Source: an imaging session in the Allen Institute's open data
# A visual cortex neuron whose best synapses follow the screen far more closely than its firing does

The best eight of 56 synapses recorded on one neuron in mouse primary visual cortex are enough to tell, 78% of the time, which two seconds of a five-minute noise movie the animal is watching. The neuron that owns them fires at largely different moments each time the movie plays. Its firing briefly becomes two to three times as likely when the mouse breaks into a run. As it begins to fire, glutamate swells across its basal dendrites, and the synapses that follow the screen most faithfully take no special part in that swell.

This account comes from one cell in one mouse over 65 minutes, with input and output recorded together. Output here means firing strong enough to show as a rise in calcium, so isolated spikes could carry more about the screen than is seen.

## The cell and the experiment

A pyramidal neuron in the upper cortex collects thousands of excitatory synapses on two sets of dendrites. Basal dendrites spread around the cell body, or soma. Apical dendrites climb into layer 1. In the usual scheme, basal dendrites receive feedforward and local input that sets what the cell responds to, while apical dendrites receive feedback that adjusts the response. Cutting off the apical tuft of such cells leaves their orientation tuning unchanged, although tuning also largely survives the loss of individual basal dendrites (Park et al., 2019, Nature Communications).

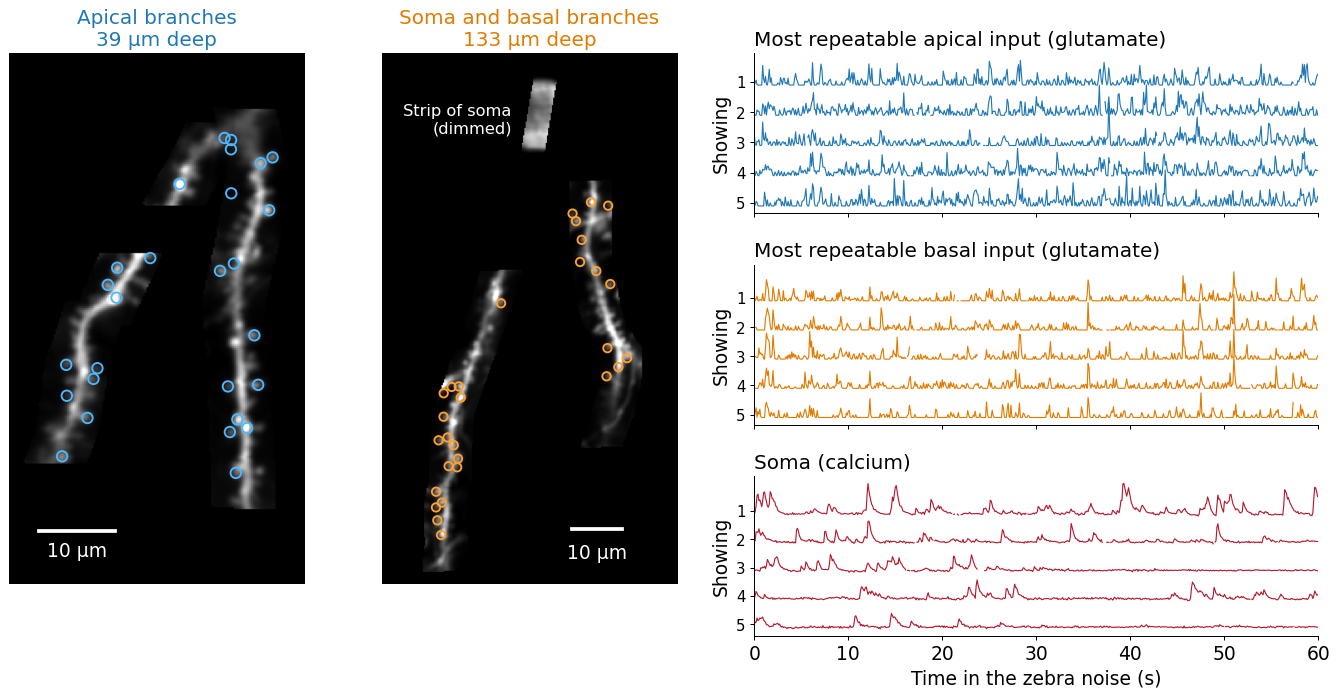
This cell's soma lay 133 µm deep, in upper layer 2/3 of a 100-day-old male mouse. Its spiny dendrites mark it as very probably pyramidal. It carried a fast green glutamate sensor, iGluSnFR4f, which resolves release at individual synapses (Aggarwal et al., 2025, Nature Methods), and a red calcium sensor, RCaMP3, which reports firing indirectly. A two-photon microscope followed both colours at two depths, at more than 100 frames per second.

The sample holds 56 sites of glutamate release, circled above and called inputs here. Twenty-seven lay on two apical branches 39 µm deep. Twenty-nine lay on two basal branches, roughly 20 to 85 µm from the soma. Each is probably one synapse, though some may blend neighbours. Calcium rose at both depths when the soma fired, as expected if spikes travel back into the branches of one cell.

The mouse had no task. It ran on a disc for half the session, typically at 54 cm/s. It saw five showings each of three minutes of natural film, a shuffled version of that film, and five minutes of "zebra noise", a pattern of shifting black and white stripes. It also saw gratings drifting in eight directions, 20 times each. Glutamate began to respond within about 100 ms of a grating appearing, at both depths.

## A few inputs carry much of the visual detail

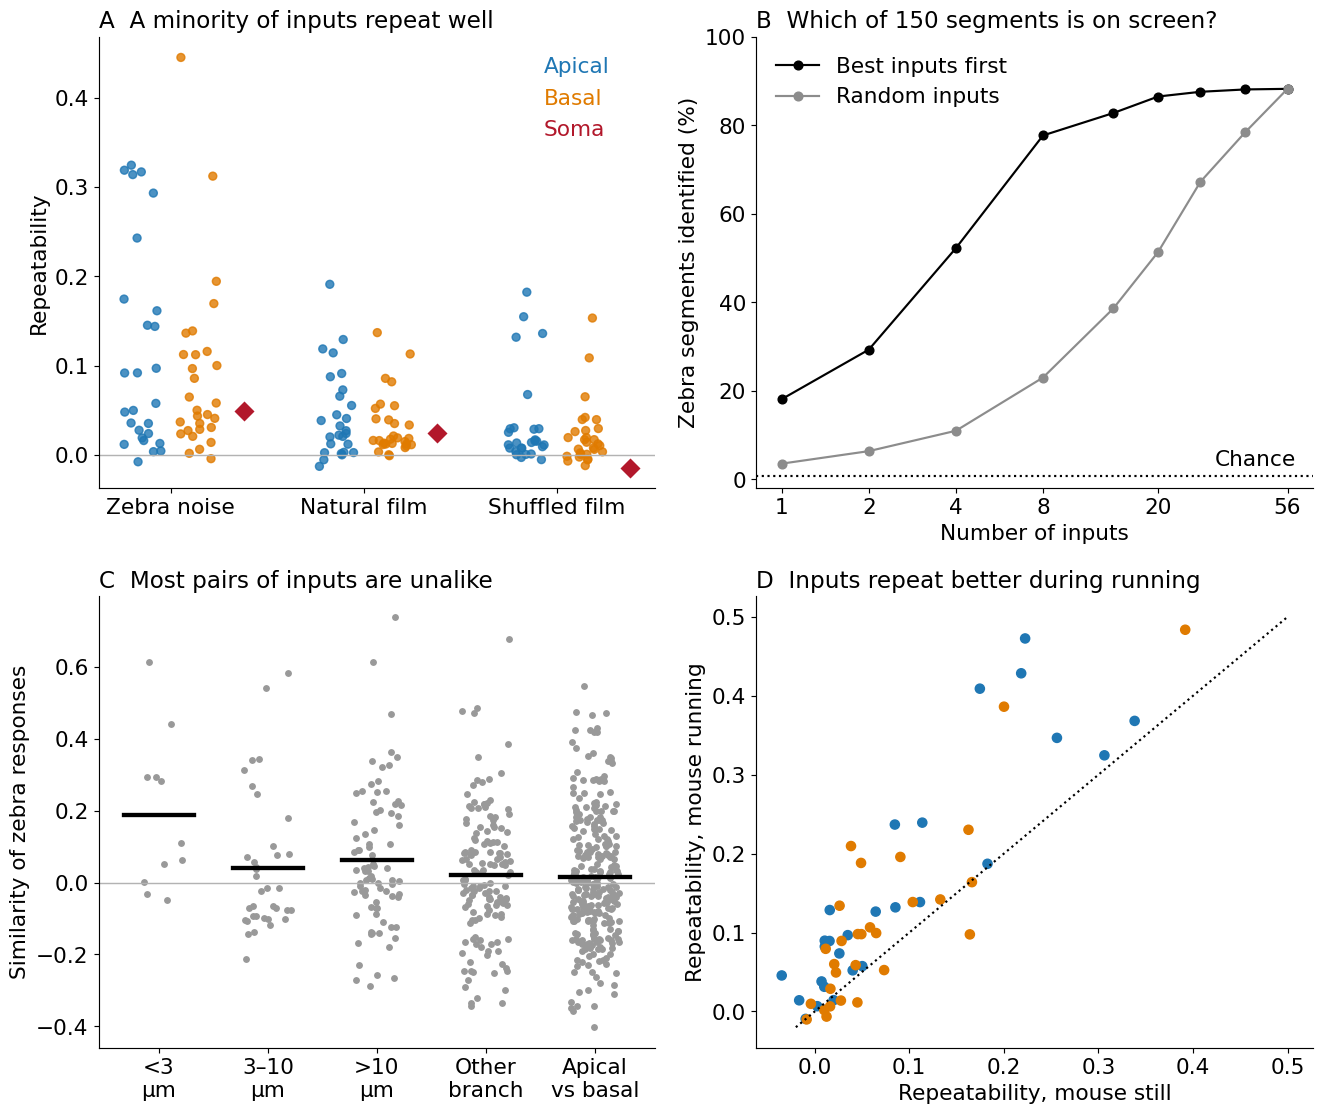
An input's repeatability is the correlation between its activity on two showings of the same movie, measured in tenths of a second. During zebra noise, 49 of the 56 inputs repeated better than chance, but most did so weakly. The median was 0.05. Eight inputs exceeded 0.2, and the best reached 0.45 (panel A). Measurement noise lowers all these values, but the ranking was only loosely related to how bright a site was.

The eight best inputs signalled in brief, scattered episodes, typically 0.2 s wide. Their most active 5% of the movie held 42 to 75% of their repeatable variance, against 22% for a signal with a bell-shaped spread of values. At their 15 favourite moments, they gave a large response on 43 to 83% of new showings.

Together, the 56 inputs identified which of 150 two-second segments was on the screen in 88% of held-out cases, where chance is 0.7% (panel B). The best single input scored 18%, the best four 52% and the best eight 78%. It took about 20 randomly chosen inputs to reach 50%. The weak inputs still add up: without the best eight, the other 48 scored 63%.

Layer 1 was no less visual than the basal tree. Mean repeatability was 0.11 for apical and 0.09 for basal inputs, and six of the best eight were apical. Neither difference exceeds chance. Whatever axons supply this tuft, some of them follow the stimulus from one fraction of a second to the next.

Natural film was a much weaker guide to the inputs' timing. Mean repeatability fell from 0.10 for zebra noise to 0.04 for film and 0.03 for shuffled film, and 48 inputs repeated better for the noise than for the film. The film's slower pace explains only part of this, since measured in whole seconds the values were 0.13 for noise and 0.07 for film. One guess is that zebra noise sweeps stronger edges through every receptive field.

## The soma repeats no better than a typical input

The soma produced 513 calcium events, about eight per minute, with a median rise in fluorescence of 47%. These are probably short bursts of spikes, and single spikes may have been missed. Events came in clusters: 34% followed the previous one within 1.5 s, against 15% expected from random timing.

The cell did respond to the kind of stimulus. It fired about 11 times a minute during zebra noise and grating blocks, and about 5 times a minute during intact or shuffled film. The mouse ran equally often during zebra noise and shuffled film, so running does not explain the difference.

The timing of its firing owed little to the movie. Its repeatability for zebra noise was 0.05, above chance but no better than that of a median input. Allowing a timing tolerance of a second or two did not help. An event recurred within a quarter of a second of the same movie moment in 10% of other showings, against 8% by chance. The soma identified movie segments at chance level, and its repeatability for natural film was not distinguishable from zero.

Any one sparse, slow signal is bound to identify few segments. Reduced to their largest events at the soma's rate and blurred like calcium, the best eight inputs each identified only 2 to 6%, and a typical input 1%. The real contrast is in timing: those events of the best inputs still recurred on about 20 to 40% of other showings.

Some loss is also unavoidable when many signals become one. The simple average of all 56 inputs identified only about 5% of segments, because most of the information lies in which input is active. A high firing threshold probably discards more. It is also possible that none of these movies contained the feature this cell responds to best.

## Inputs on the same branch mostly report different things

Averaging loses so much because the inputs are unalike. Among the 34 inputs with a usable zebra response, the repeatable parts of any two responses correlated at only 0.03 on average, on a scale where 1 means identical (panel C). That average hides both alike and opposed pairs. A quarter lay beyond 0.2 in one direction or the other, against 1% expected by chance.

Position mattered little. Similarity was 0.04 for inputs 3 to 10 µm apart on one branch and 0.06 for those further apart. It was 0.02 between branches, and the same between apical and basal inputs. The small advantage of sharing a branch was only just beyond chance. The most similar pair of all, at 0.74, lay 25 µm apart.

Only immediate neighbours stood out, and on thin evidence, with a similarity of 0.19 for the 11 pairs closer than 3 µm. They also shared more of their fluctuations from showing to showing, with a correlation of 0.06 against about 0.02 further along the branch. This could be real clustering, or light and glutamate spreading between adjacent sites.

Other work finds that neighbouring synapses in mouse visual cortex do not share orientation preference, although their receptive fields tend to overlap (summarised and modelled by Kirchner and Gjorgjieva, 2021, Nature Communications). The weak order here fits that picture. Each branch probably samples many presynaptic cells with different preferences, so that a given moment of the movie excites only a few of its synapses.

## Running strengthens the visual signal arriving at the synapses

During running, the mean repeatability of inputs for zebra noise rose from 0.08 to 0.13, and 46 of the 56 improved (panel D). Both apical and basal inputs gained. For natural film it rose from 0.04 to 0.07. Running and resting showings alternated through the session, so slow drift is an unlikely cause.

At movie moments seen in both states, the repeatable variance was 1.7 times as large during running, and the mean glutamate signal rose only about 10%. The much larger unrepeatable variance fell to 0.94 times its resting value, which left the total unchanged. A steadier gaze could produce that pattern as well as stronger responses could. However, the rhythmic response to single gratings, whose size should depend little on gaze, had about twice the power during running. A shift in focus may add to the gain, which was 2.2-fold at sites that brightened during running and 1.3-fold at the 18 that dimmed.

Running is known to make visual cortical neurons respond more reliably (Christensen and Pillow, 2022, Nature Communications). Here the improvement is already present in the glutamate that one cell receives, so it probably reflects, at least in part, stronger responses in the presynaptic neurons. Arousal could be the cause as easily as locomotion. The soma's repeatability stayed at 0.03 or less in both states, too weak to tell whether it shared the gain.

## Gratings set the timing of release more than its amount

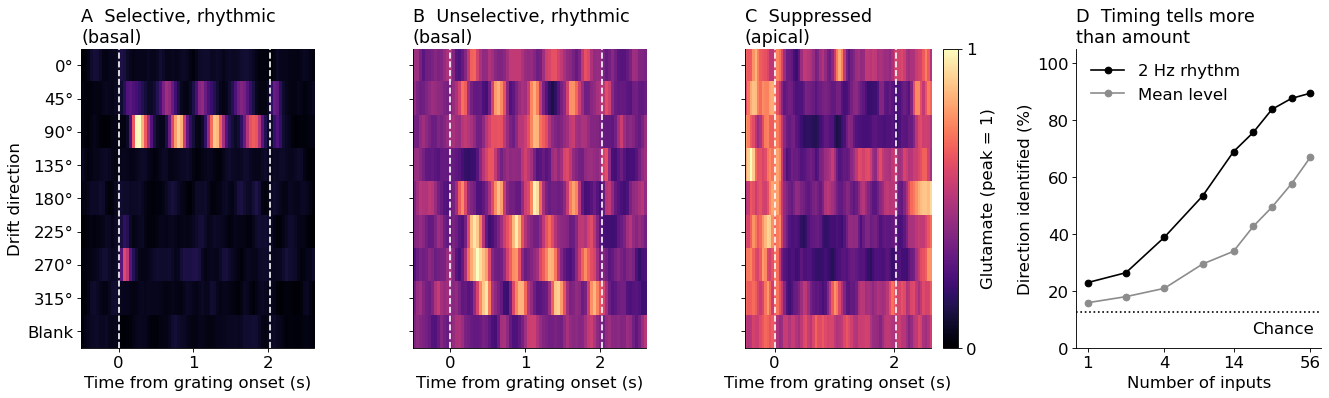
The gratings carried two bright bars past each point of the screen every second. Thirty-seven of the 56 inputs, 17 apical and 20 basal, followed this 2 Hz rhythm, most of them with a modest ripple. Fewer, 14 to 25 depending on the test, changed their mean level significantly with the direction of drift.

One basal input was highly selective. It delivered four clean pulses at its preferred direction, averaging seven times its level on a blank screen, and responded only briefly to the opposite direction (panel A). Others pulsed for many directions, at a different phase for each (panel B). Two apical inputs were suppressed by gratings, the clearer one by 37% relative to a blank screen (panel C).

The size and phase of the rhythm identified the direction on 89% of held-out trials, against 67% for mean levels and 12.5% by chance (panel D). Running helped here too: the rhythm gave the right answer on 98% of running trials and 78% of resting trials. This readout depends on each grating starting at a repeatable position, so it says as much about where the bars are as about their direction.

Such locking is expected from presynaptic cells whose receptive fields have separate light and dark zones, as thalamic cells and cortical simple cells do. Its prevalence suggests that many of this neuron's active inputs, even in layer 1, preserve the position of edges. The soma itself was only loosely selective. It fired on 10 of 20 trials for each of its two best directions and on 3 of 20 blank trials, and the evidence for any direction preference was borderline.

## The start of a run excites the cell for about a second

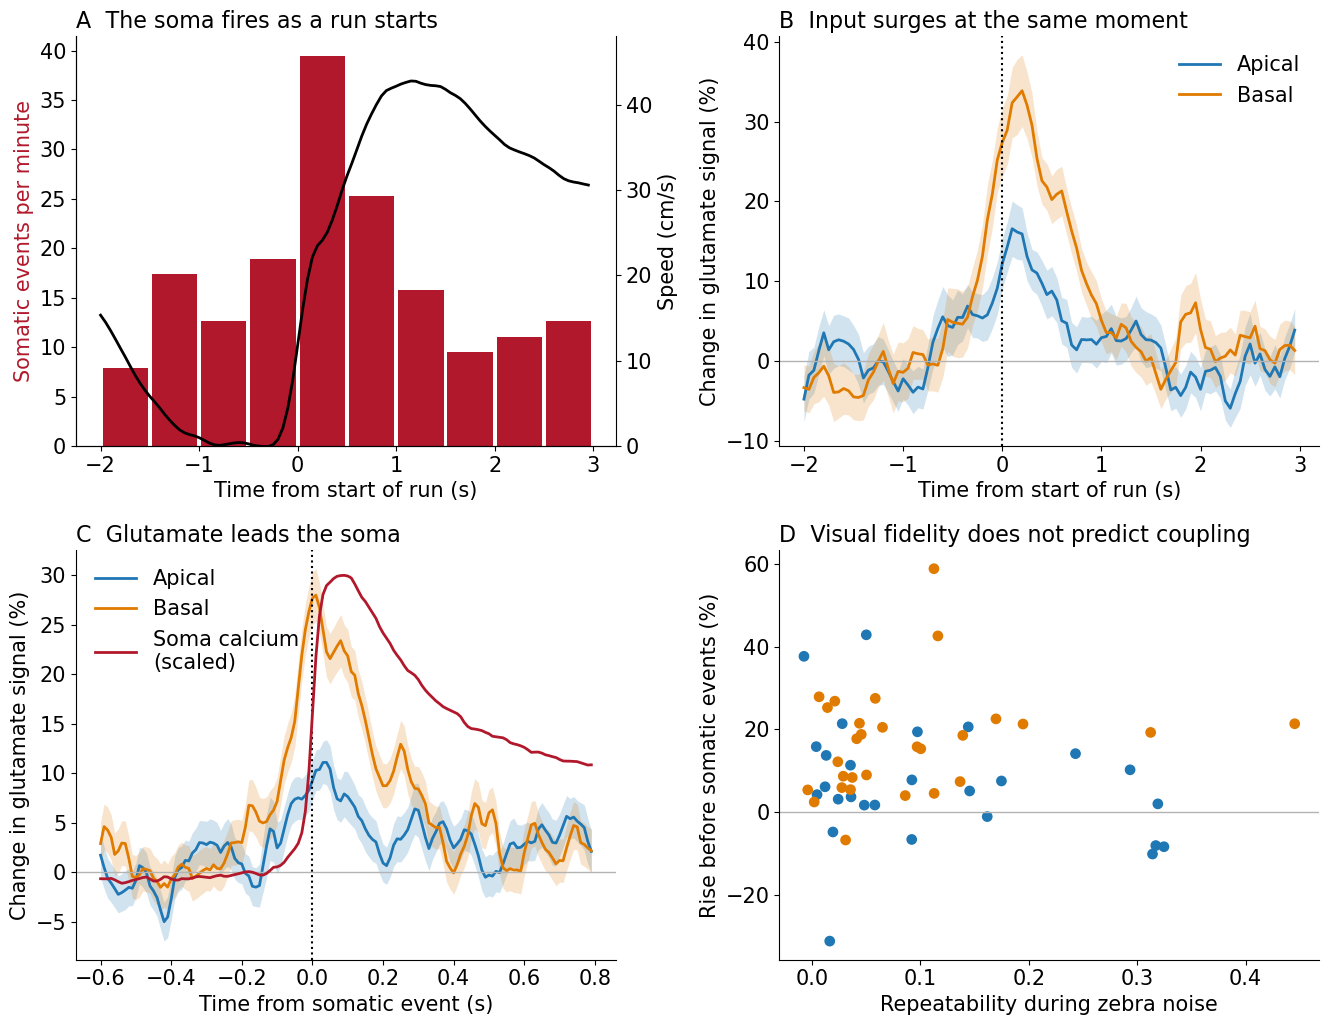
The mouse broke into a run 76 times, often after only a brief pause. In the first second of a run, the soma fired at 32 events per minute, against 11 at nearby times (panel A). Sustained running did little on average: the rate was 6.5 per minute during steady running and 5.3 during prolonged rest.

Glutamate followed the same course (panel B). In the first half second it rose by 28% on basal dendrites and 13% on apical dendrites, with clear increases at about half of the basal and a fifth of the apical inputs. Two seconds after the start it was back near baseline, although the mouse was on average still running. Running therefore acted on this cell in two ways, with a brief widespread volley at the start and a lasting gain in visual signal afterwards.

Brain movement is a serious rival here, since a 7 Hz ripple, probably from the stride, appeared in the basal signals during steady running. However, the soma's green brightness, a rough gauge of such movement, changed by only about 2% at run starts. Discounting that change and any leak of the calcium signal left rises of 20% and 11%.

The effect has limits. The soma fired at only 31 of the 76 starts, and these account for 8% of its events. Its rate at starts nearly halved between the two halves of the session, as did its rate at nearby times. Both basal branches rose more than either apical branch, but this advantage shrank in the second half.

Layer 2/3 cells in this area can respond to the start of running even in darkness (Mahringer et al., 2022, Peer Community Journal). One guess is that a motor or arousal signal excites nearby cortical neurons, which relay it to these basal dendrites. Another is that the eyes move as the run begins and jolt the retinal image. This session cannot separate the two.

## Firing rides on a broad swell of mostly basal input

Across 333 well-separated somatic events, in the 100 ms before calcium was halfway up, glutamate stood 17% above baseline on basal dendrites and 6% above on apical dendrites (panel C). About a third of the basal inputs and a few apical ones rose significantly. The basal swell reached half its height about 50 ms before the somatic calcium did, and lasted about 200 ms. It was as large when the mouse was resting, so run starts do not account for it.

Most of the swell accompanied the firing. Calcium began to climb about 40 ms before its halfway point. In the 100 ms before that first climb, basal glutamate was up by only 8%, and the apical rise of 2% was within chance. In the following 100 ms the basal rise averaged 23%.

The swell had mostly faded while calcium was still high, which argues against a simple leak between the two colours. Removing everything that tracked calcium reduced the 17% and 6% to about 10% and 4%, although the gap between basal and apical inputs was then uncertain. The soma's weak movie response also resembled the summed basal input more than the summed apical input, with rough similarities of 0.37 and 0.10.

Some inputs were more tied to firing than others, but visual fidelity did not predict which (panel D). The rank correlation between an input's repeatability and its rise before firing was −0.04, though single inputs are noisy enough to hide a modest link. An input's response to run starts was a weak guide, with a correlation of about 0.3 for somatic events far from any start. Much of that link reflects the difference between basal and apical inputs.

These inputs are a small sample of the cell's drive. Their sum ranked the start of a somatic event above a quiet moment only 62% of the time, where chance is 50%. The likely mechanism is that the cell fires when many presynaptic neurons become active together, and the sampled synapses are witnesses to that wider event. Their rise does not prove that they triggered it.

## What this cell suggests

The measurements show diverse visual inputs on both dendritic trees, a few of them very well timed, and an output that follows the movies about as loosely as a typical input does. They fit the usual scheme in that basal input is the more closely tied to firing. They depart from its simplest form in that the apical input is just as visual, while the signal at the start of a run is, if anything, stronger on the basal side.

One interpretation is that dissimilar visual inputs largely average out on this tree, while a modest rise shared by many inputs adds up and carries the cell over threshold. That remains a guess. Only four branches were sampled, active synapses were easier to find than quiet ones, and inhibition was invisible. The soma's detected events also fell from 84 to 31 between the first and last zebra showing, through adaptation, fading of the sensor or both. A neighbouring cell better matched to these movies might follow them closely.

